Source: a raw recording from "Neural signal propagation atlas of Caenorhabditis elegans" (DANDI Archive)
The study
The authors activate single head neurons of C. elegans one at a time with light while imaging calcium across the head, and compare how activity propagates with the anatomical wiring.

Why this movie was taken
It is one excerpt of many recordings made to build the atlas, not chosen for what it shows, and may be uneventful. The worm is an immobilized, awake young adult, wild-type background (AML462), with nuclear GCaMP6s (brighter with more calcium) and the light-activated actuator GUR-3/PRDX-2 throughout its neurons. Left: fluorescence; small spots are neuronal nuclei, much larger blobs probably not neurons. Right: change from the first 7 s, orange up, blue down, saturating at +/-100%, each frame averaged with the one before. Two-photon pulses: aimed at ADER, 7.3-7.8 s (33% from left, 49% from top of each panel); at an unidentified neuron, 48.8-49.3 s (25%, 48%). A ring marks the aim from 3 s before, red during the pulse. Each frame is a maximum projection of about 25 planes, 2 per second, 0-59.01 s; depth is lost. Motion and bleaching are uncorrected: movement gives paired orange and blue edges, and a flash only during a pulse can be artefact. Scale not recorded; view may be rotated or mirrored.

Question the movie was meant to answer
Does calcium change in the targeted neuron or in others around each pulse, and if so where, when and in which direction?

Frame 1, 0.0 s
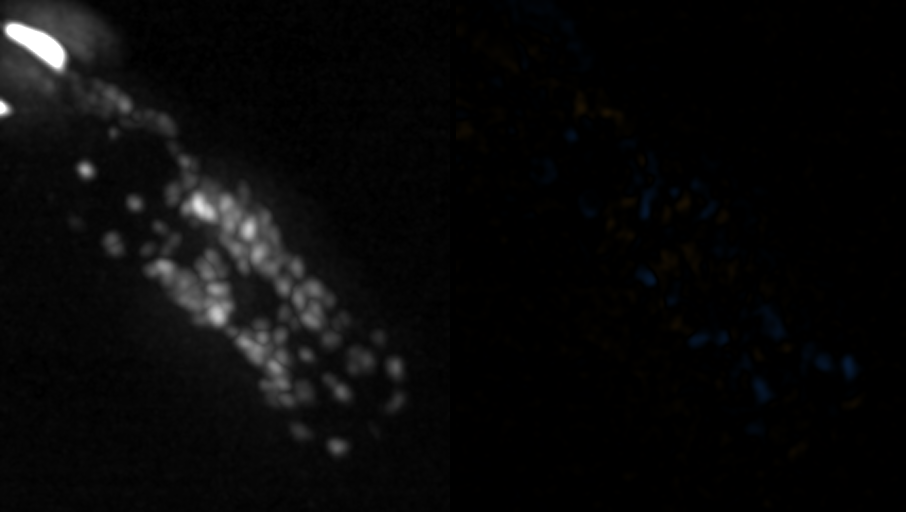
This is the head nervous system of an awake, immobilized worm, caught before any stimulation. GCaMP6s sits in the neuronal nuclei, so each spot reports one neuron's calcium, while the axons and synapses of the nerve ring are unlabelled. Two dense bands of nuclei, the head ganglia, flank a darker middle where the pharynx and neuropil probably lie. A thin file of nuclei trailing from one band is probably the retrovesicular ganglion leading into the ventral cord, which would put the nose at the opposite end. The intensely bright bodies beyond that file are probably not neurons.

Most C. elegans neurons signal with graded potentials, through chemical synapses, gap junctions and released neuropeptides. Light acting on GUR-3/PRDX-2 should depolarize a chosen cell. The first target, ADER, is known as a dopaminergic mechanosensory neuron; the test is whether its calcium rises and whether other neurons follow.

For now the network is near rest. Several discrete nuclei, one beside the central gap and others toward the presumed nose, sit below their average over the first 7 s. Bleaching would do the opposite, but a single sweep can also catch a nucleus slightly off its brightest depth, so this alone is no sign that those neurons are less active.

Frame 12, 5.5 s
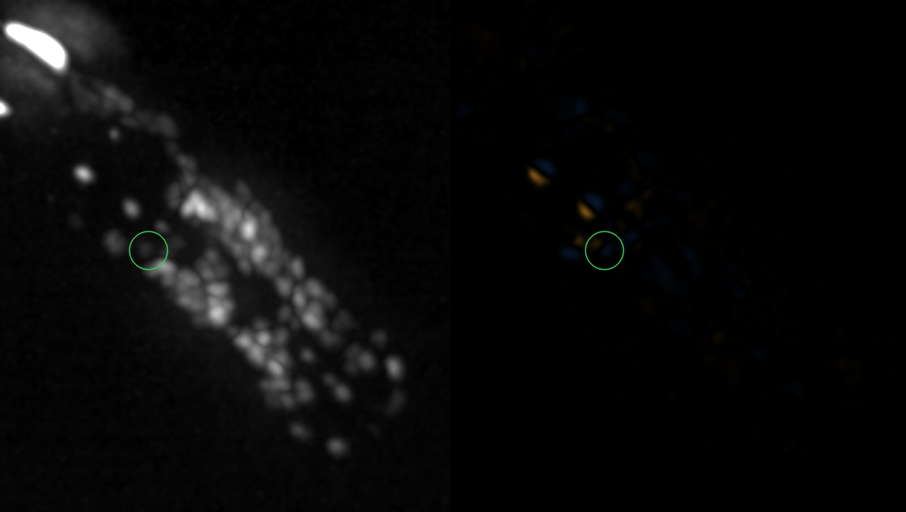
The neurons are still near resting activity, and ADER has not yet been stimulated: its ring only marks the aim, around a dim nucleus. That dimness could mean low resting calcium, as others suspected when they found ADE too dim to image with GCaMP (PMC4872038), but also low GCaMP6s expression or depth, so only a change from this baseline will be informative.

What does happen is mechanical. At 5.5 s, several sparse nuclei behind the dense ganglia jump together by roughly half a nuclear width, giving paired rises and falls on opposite sides of the two brightest, while the ganglia hold still. Calcium entry would brighten a whole nucleus instead. A local contraction of pharyngeal or body-wall muscle is a plausible cause, since immobilization does not silence the worm, but neither muscle is visible. The movement reaches ADER's surroundings, so a small change there would be hard to trust.

The nuclei that looked low at the start returned to baseline by 1 s without a sustained rise, so no spontaneous activation followed.

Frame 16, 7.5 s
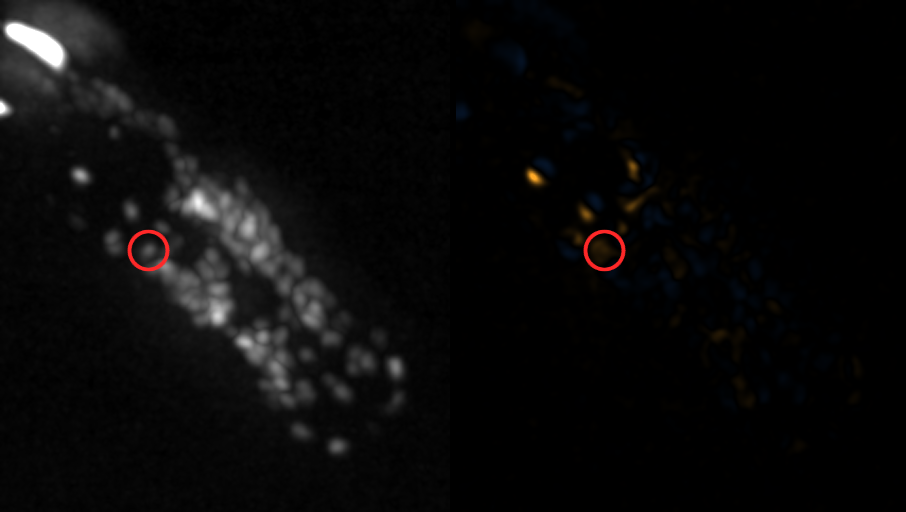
ADER is now being stimulated, and its nucleus flashes: in raw fluorescence it is about twice as bright at 7.5 s as just before, which the averaged change map shows only as a weak, fairly even rise. A doubling within a single sweep is abrupt for calcium-bound GCaMP6s in a nucleus, so the stimulating light probably excites the sensor directly. Calcium entry through channels opened by GUR-3/PRDX-2 signalling could add to it, but only a rise that outlasts the pulse would count as ADER's response. The flash is confined to the aimed nucleus; ADER's near neighbours do not brighten with it, so the light seems well placed.

The tissue also moves again. The sparse nuclei behind the ganglia jumped at 5.5 s, were back by 6.5-7.0 s, and now jump farther in much the same direction, with paired edges along the rear of the neighbouring ganglion. Because the same movement came before the pulse, it is probably spontaneous muscle activity rather than something ADER evoked. No other neuron shows a convincing whole-nucleus increase, so there is no sign of propagation yet.

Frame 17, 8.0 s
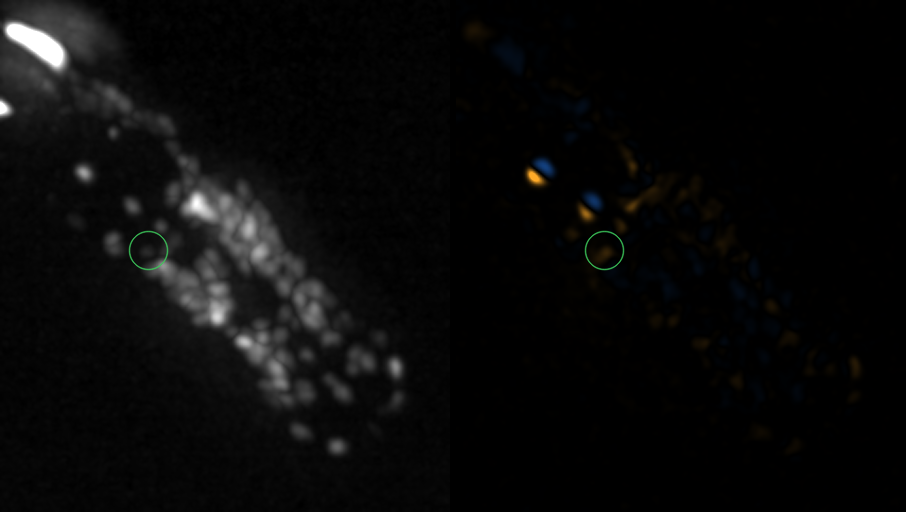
ADER shows no calcium response now that the pulse is over. In raw fluorescence its nucleus has fallen from twice its resting brightness to slightly below it, and the weak, off-centre patch left in the ring is probably carried over by averaging with the previous time point. GCaMP6s is slow to dim, so a real calcium rise should still be present or growing 0.2 s after the light ends. The immediate loss points to fluorescence excited by the stimulating light itself. A slower rise is still possible.

The mechanical shift is already relaxing: the sparse nuclei behind the ganglia have returned about halfway from their position during the pulse, and their stronger paired edges reflect averaging over the two moments. A brief twitch that is reversing suits a short muscle contraction. Faint increases also spread along the rear of the neighbouring ganglion. Weak synaptic or extrasynaptic recruitment could do this, but the area is next to moving tissue and no nucleus brightens strongly, so I would not call it propagation.

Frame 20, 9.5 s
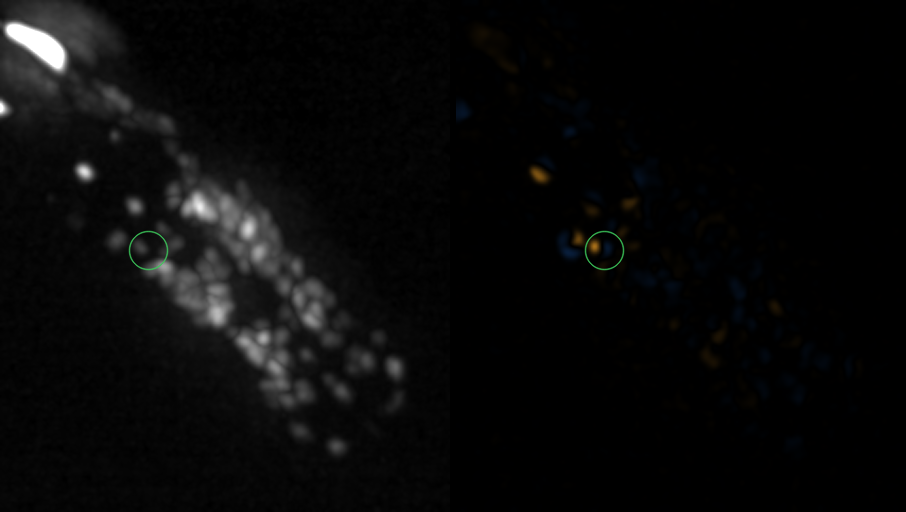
ADER still shows no clear calcium response. The weak patch left after the pulse is gone by 8.5 s, replaced by a slight fall, so the brightening at 7.5 s was probably stray light or movement. From 9.0 s, and more strongly at 9.5 s, a rise on one side of the ring is paired with a fall on the other, as if the dim nucleus had slid toward the ring's edge. Its outer neighbour shows the opposite pairing, so the two nuclei appear to draw together. Local tissue squeezing, probably by muscle, could do this. The rise within the ring is stronger than the fall, so a slow, modest calcium increase in ADER could be hidden beneath the movement.

The brightest sparse nucleus behind the ganglia first returns toward its starting position, then brightens over most of its area by 9.5 s. That could be a calcium rise, but this nucleus has moved repeatedly, so refocusing is as likely. The faint increases along the ganglion's rear have mostly faded, which argues against recruitment there.

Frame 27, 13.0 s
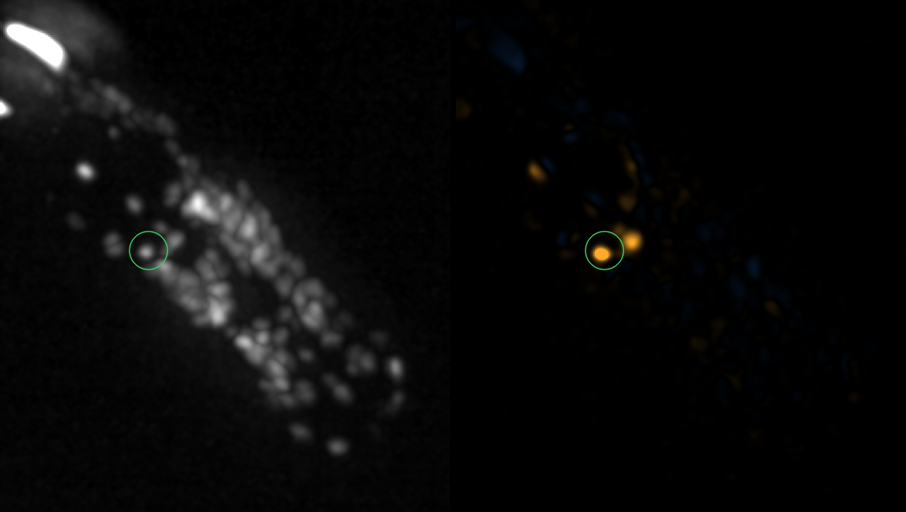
ADER is now showing a real, slow calcium rise. The paired rise and fall across its nucleus gives way at about 10.5 s to a growing one-sided increase, with no matching loss by 11 s. By 13.0 s the nucleus is more than four times its resting brightness in raw fluorescence. Movement would not explain this steady growth. A lag of about 3 s after the light is plausible if GUR-3/PRDX-2 signalling builds gradually and calcium must then reach the nucleus, although spontaneous activation cannot be excluded.

A second nucleus just outside the ring, toward the opposite ganglion, starts almost together with ADER and climbs more slowly, to about three times its resting brightness and still increasing at 13.0 s. ADER may have recruited it through synapses, gap junctions or released transmitter. It did not flash during the pulse as ADER did, which makes direct stimulation by stray light less likely, but shared input would look similar.

The brightest sparse nucleus behind the ganglia also drifts upward, by roughly a fifth to a third since 10 s. Movement still makes it flicker, so this is only a possible calcium rise. Elsewhere, no comparable rise appears.

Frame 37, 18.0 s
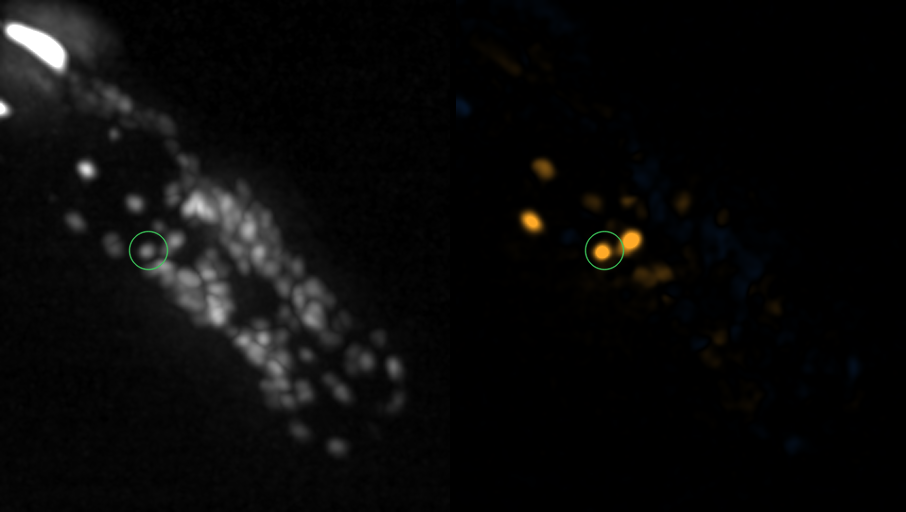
ADER's calcium stays high about 10 s after the light ended, and a third neuron now joins. ADER and its partner toward the opposite ganglion both remain strongly raised, though ADER's raw fluorescence is lower than at 13.0 s, so its rise has levelled off. Sustained GUR-3/PRDX-2 signalling, or slow clearance of calcium, could hold it up.

The recruit is a dim, sparse nucleus behind the ganglia. It rises faintly by 14.0 s and climbs to about four times its resting brightness by 18.0 s. Motion does not explain this growth, and it did not flash during the pulse, nor do the nuclei between it and ADER change, which argues against stray light. Its late onset, about 6 s after the pulse, would suit multistep or extrasynaptic signalling, perhaps dopamine or peptides, but spontaneous activity is equally possible.

The ganglion beside ADER shows a weak, diffuse rise from 16.5 s, still uncertain. The brightest sparse nucleus keeps flickering with movement, yet followed along its path it averages about a third above rest since 12 s, while a neighbour that moves with it gains under a tenth. A modest calcium rise is therefore likely there.

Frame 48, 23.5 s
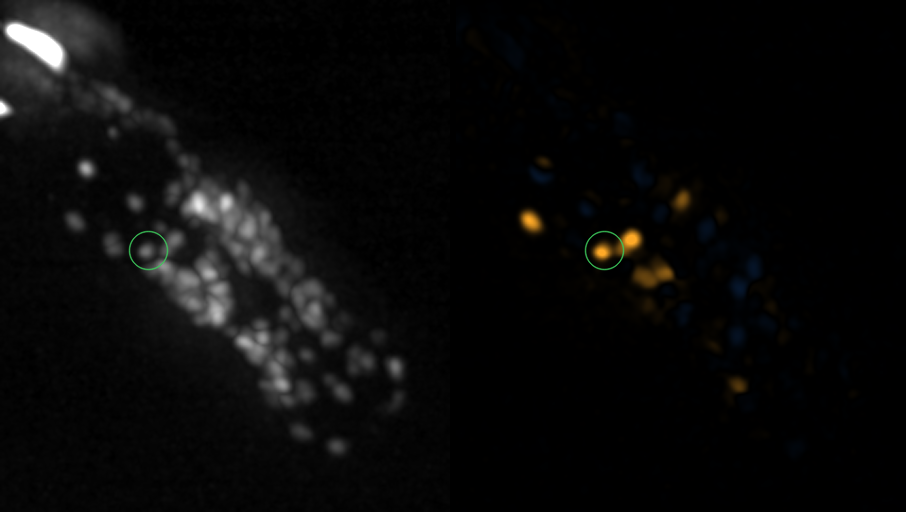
ADER's calcium is starting to fall while activity builds in other neurons. ADER's increase stays high but is smaller and weaker by 23.5 s, and its partner also eases slightly, consistent with channels closing and calcium being cleared. The recruit behind the ganglia remains strongly raised, so it is probably sustaining its own activity or receiving continuing input.

The uncertain rise in the ganglion beside ADER now looks real: two or so adjoining nuclei strengthen by about 21 s and hold. In the opposite ganglion, one nucleus climbs gradually from about 16 s and now stands out in raw fluorescence, nearly doubled. It rises in step with one of the two beside ADER, so the pair may share an input. Such slow, scattered recruitment would suit multistep or extrasynaptic signalling from ADER, but unrelated spontaneous activity is equally possible. A nucleus nearer the presumed nose brightens only at 23-23.5 s, so it needs confirming.

A few nuclei of the opposite ganglion decline gradually, by 15-30%, while the typical nucleus keeps its brightness. That selectivity argues against bleaching, so calcium may be falling there, though inhibition is unproven. The brightest sparse nucleus is closer to its starting level.

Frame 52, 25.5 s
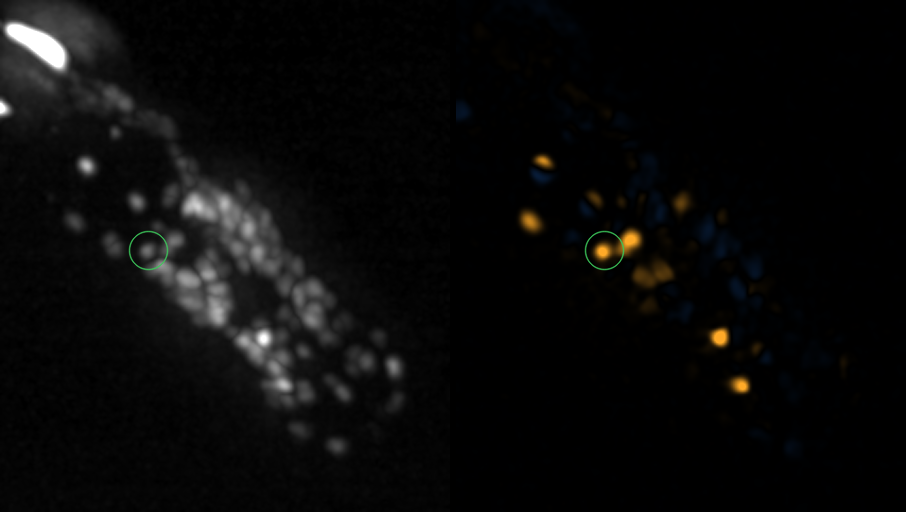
Two neurons in the part of the ganglion nearer the presumed nose now activate strongly, while ADER's own signal goes on fading. The nucleus I wanted confirmed at 23.5 s climbs to about twice its resting brightness by 24-25 s. A second one, a little behind it, starts about 1 s later, going from almost nothing at 24.0 s to about two and a half times rest at 25.5 s, and becomes one of the brightest nuclei in raw fluorescence. Neither shows paired edges, so calcium entry is more likely than movement. The second neuron's steep rise suggests strong depolarization opening voltage-gated calcium channels. Their near-coincident onsets could reflect gap-junction coupling or shared input. Starting about 16 s after the pulse, with no visible sequence linking them to ADER, they may well be spontaneous.

ADER and its partner stay high but keep declining slowly. The recruit behind the ganglia weakens and the one in the opposite ganglion passes its peak, probably as calcium is cleared, while the nuclei beside ADER hold.

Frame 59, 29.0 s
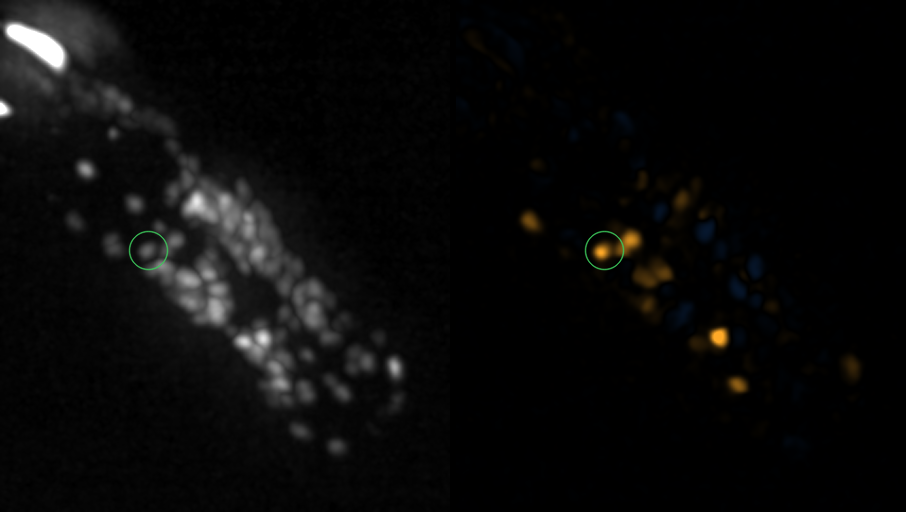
The two front neurons recruited together now part ways, which weakens the idea of tight coupling or a simple shared drive. The one nearer the presumed nose peaks near 25 s and then fades slowly, as if its depolarization were brief. The one behind it holds a plateau at about two and a half times its resting brightness, dimming only in single sweeps when slightly off depth, which suggests continuing calcium entry. A neighbour beside it rises faintly by 29.0 s, too weakly to call recruitment.

ADER and its partner now decline gradually, the partner more clearly, while the recruit behind the ganglia keeps fading. The nuclei beside ADER hold a moderate rise. The brightest sparse nucleus loses its paired edges by 29.0 s, so the tissue there is near its starting position; ADER's persisting rise is therefore unlikely to be movement.

Several discrete nuclei in the opposite ganglion have sunk gradually, the clearest to about 30% below baseline. Uniform bleaching explains that patchiness poorly, so calcium may have fallen there, though inhibition by ADER is unproven.

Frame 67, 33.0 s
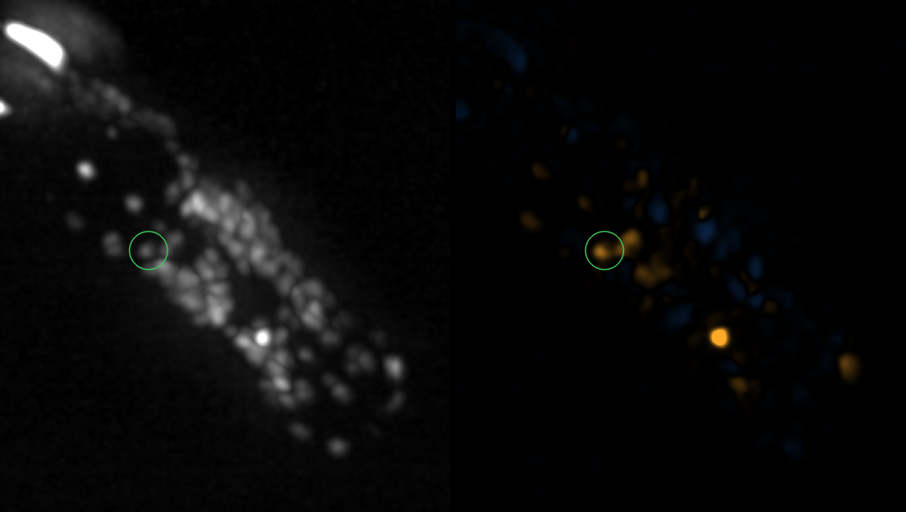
ADER's response is winding down while one front neuron stays strongly active. ADER and its partner dim together, more clearly by 33.0 s, consistent with GUR-3/PRDX-2 drive fading and calcium being cleared. Some of the last step may be mechanical: a brief tissue shift at 32.0 s puts paired edges through the rear nuclei, then reverses. The recruit behind the ganglia fades to a weak rise, and the nuclei beside ADER ease slightly.

The front neuron on a plateau at 29.0 s is still there, so continuing depolarization and calcium entry are more likely than slow indicator decay. Its companion nearer the nose has lost about two thirds of its peak but stays above baseline, and the faint neighbour has faded without being recruited. That independence fits spontaneous activity better than a shared wave from ADER.

In the opposite ganglion, the earlier recruit is lost by 30.5 s, while the nucleus that fell most dips further, to about 40% below baseline, probably from reduced calcium. A nucleus at the presumed nose end has strengthened gradually and is clearly raised by 32.5-33.0 s, but depth changes make it flicker.

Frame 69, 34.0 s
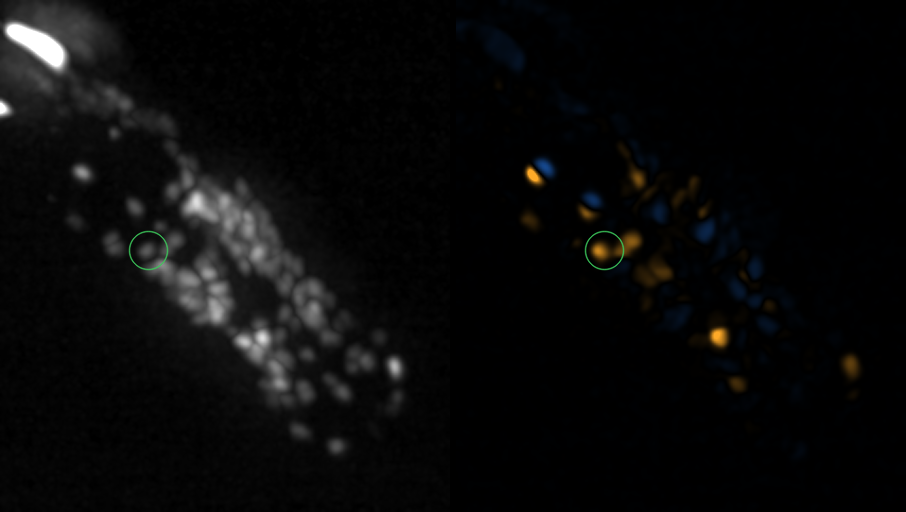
The front neuron that has been strongly active is still depolarized. At 34.0 s its nucleus looks dimmer in raw fluorescence and no longer stands out from its neighbours, but the drop and partial recovery occur from one sweep to the next, faster than GCaMP6s should follow, and the same flicker appears in distant nuclei that share no obvious connection. A slight change of sampled depth explains that better than a stop in calcium entry. Its rise stays even, without strong paired edges, about 9 s into the plateau. In other C. elegans neurons such prolonged states have been recorded electrically: RMD shows bistable depolarization that outlasts its stimulus (PMC6401061).

The sparse nuclei behind the ganglia jump together at 33.5 s and are about halfway back by 34.0 s, a brief twitch most likely pulled by muscle, while the ganglia hold still. ADER and its partner regain a little of their increase, so the sharper dimming I noted at 33.0 s was probably partly mechanical, and ADER's calcium is still raised 26 s after the pulse.

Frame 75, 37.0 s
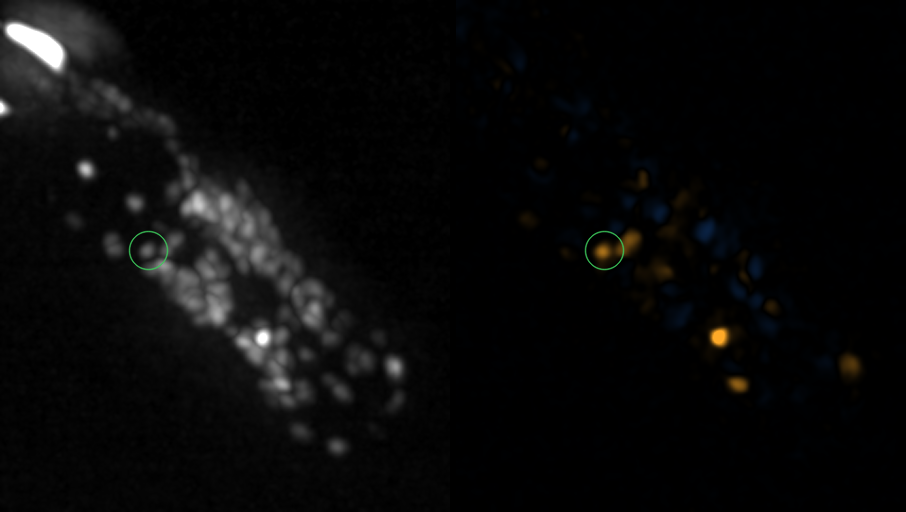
The strongly active front neuron keeps its plateau. Its nucleus holds an even rise throughout, and at 37.0 s it is again among the brightest neuronal nuclei, two and a half times its resting level. Its raw fluorescence flickers faster than GCaMP6s usually decays, so the dips between are probably small depth shifts rather than pauses in calcium entry.

Its companion nearer the nose reactivates more smoothly, from a partial rise at 34.0 s to about twice rest at 35.5-36.0 s, then begins to ease. The two neurons therefore overlap again after parting, which keeps occasional shared input possible, although each follows its own time course. A nucleus beside ADER and the earlier recruit of the opposite ganglion also recover weakly between 34 and 37 s, again together. Beginning 26 s or more after the pulse, all this is probably spontaneous, and it suggests that the latter pair share an input of their own.

ADER and its partner fade slowly but remain raised. The sparse nuclei behind the ganglia return to position by 34.5-35.0 s, as if the muscle had relaxed, so ADER's persisting signal is unlikely to be displacement.

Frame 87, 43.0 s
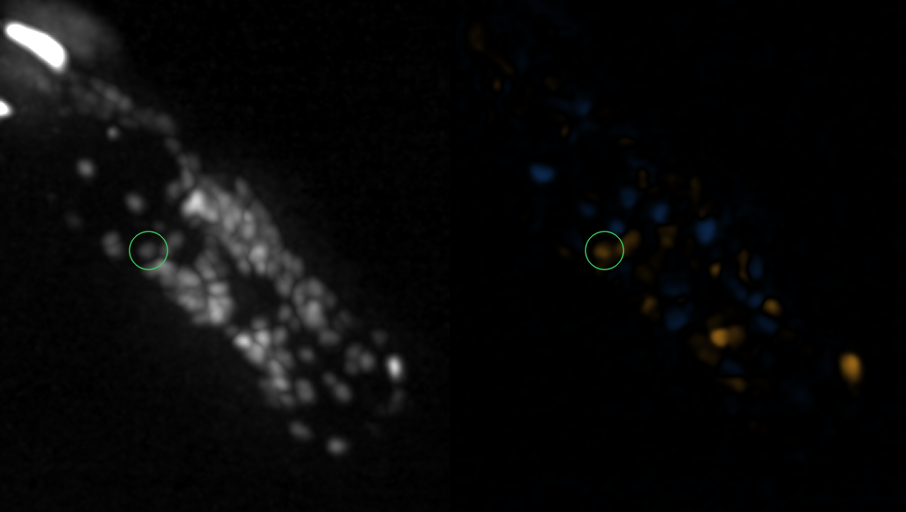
The strongly active front neuron is now switching off after about 15 s. Its calcium holds until about 39.5 s, then declines gradually to less than half its plateau by 43.0 s, and its nucleus no longer stands out in raw fluorescence. Its depolarization and calcium entry have probably ended, with the sensor and calcium clearing slowly. Its companion nearer the nose fades to a weak rise, while a neighbour beside it has been rising weakly since about 37 s, before the strong neuron faded.

The nucleus at the presumed nose end strengthens instead, suggesting continuing calcium entry, though its changing outline means depth contributes to the flicker.

ADER and its partner fade to about a fifth of their peaks, as expected if the light-driven signal is spent and calcium is being cleared. The recruit behind the ganglia returns to baseline.

The brightest sparse nucleus falls evenly from about 39-40 s to some 40% below its starting level. The tissue has stopped jumping, its outline is unchanged, and a neighbour that used to move with it falls only about 10%, so calcium has probably dropped there: a neuron active at rest becoming less so.

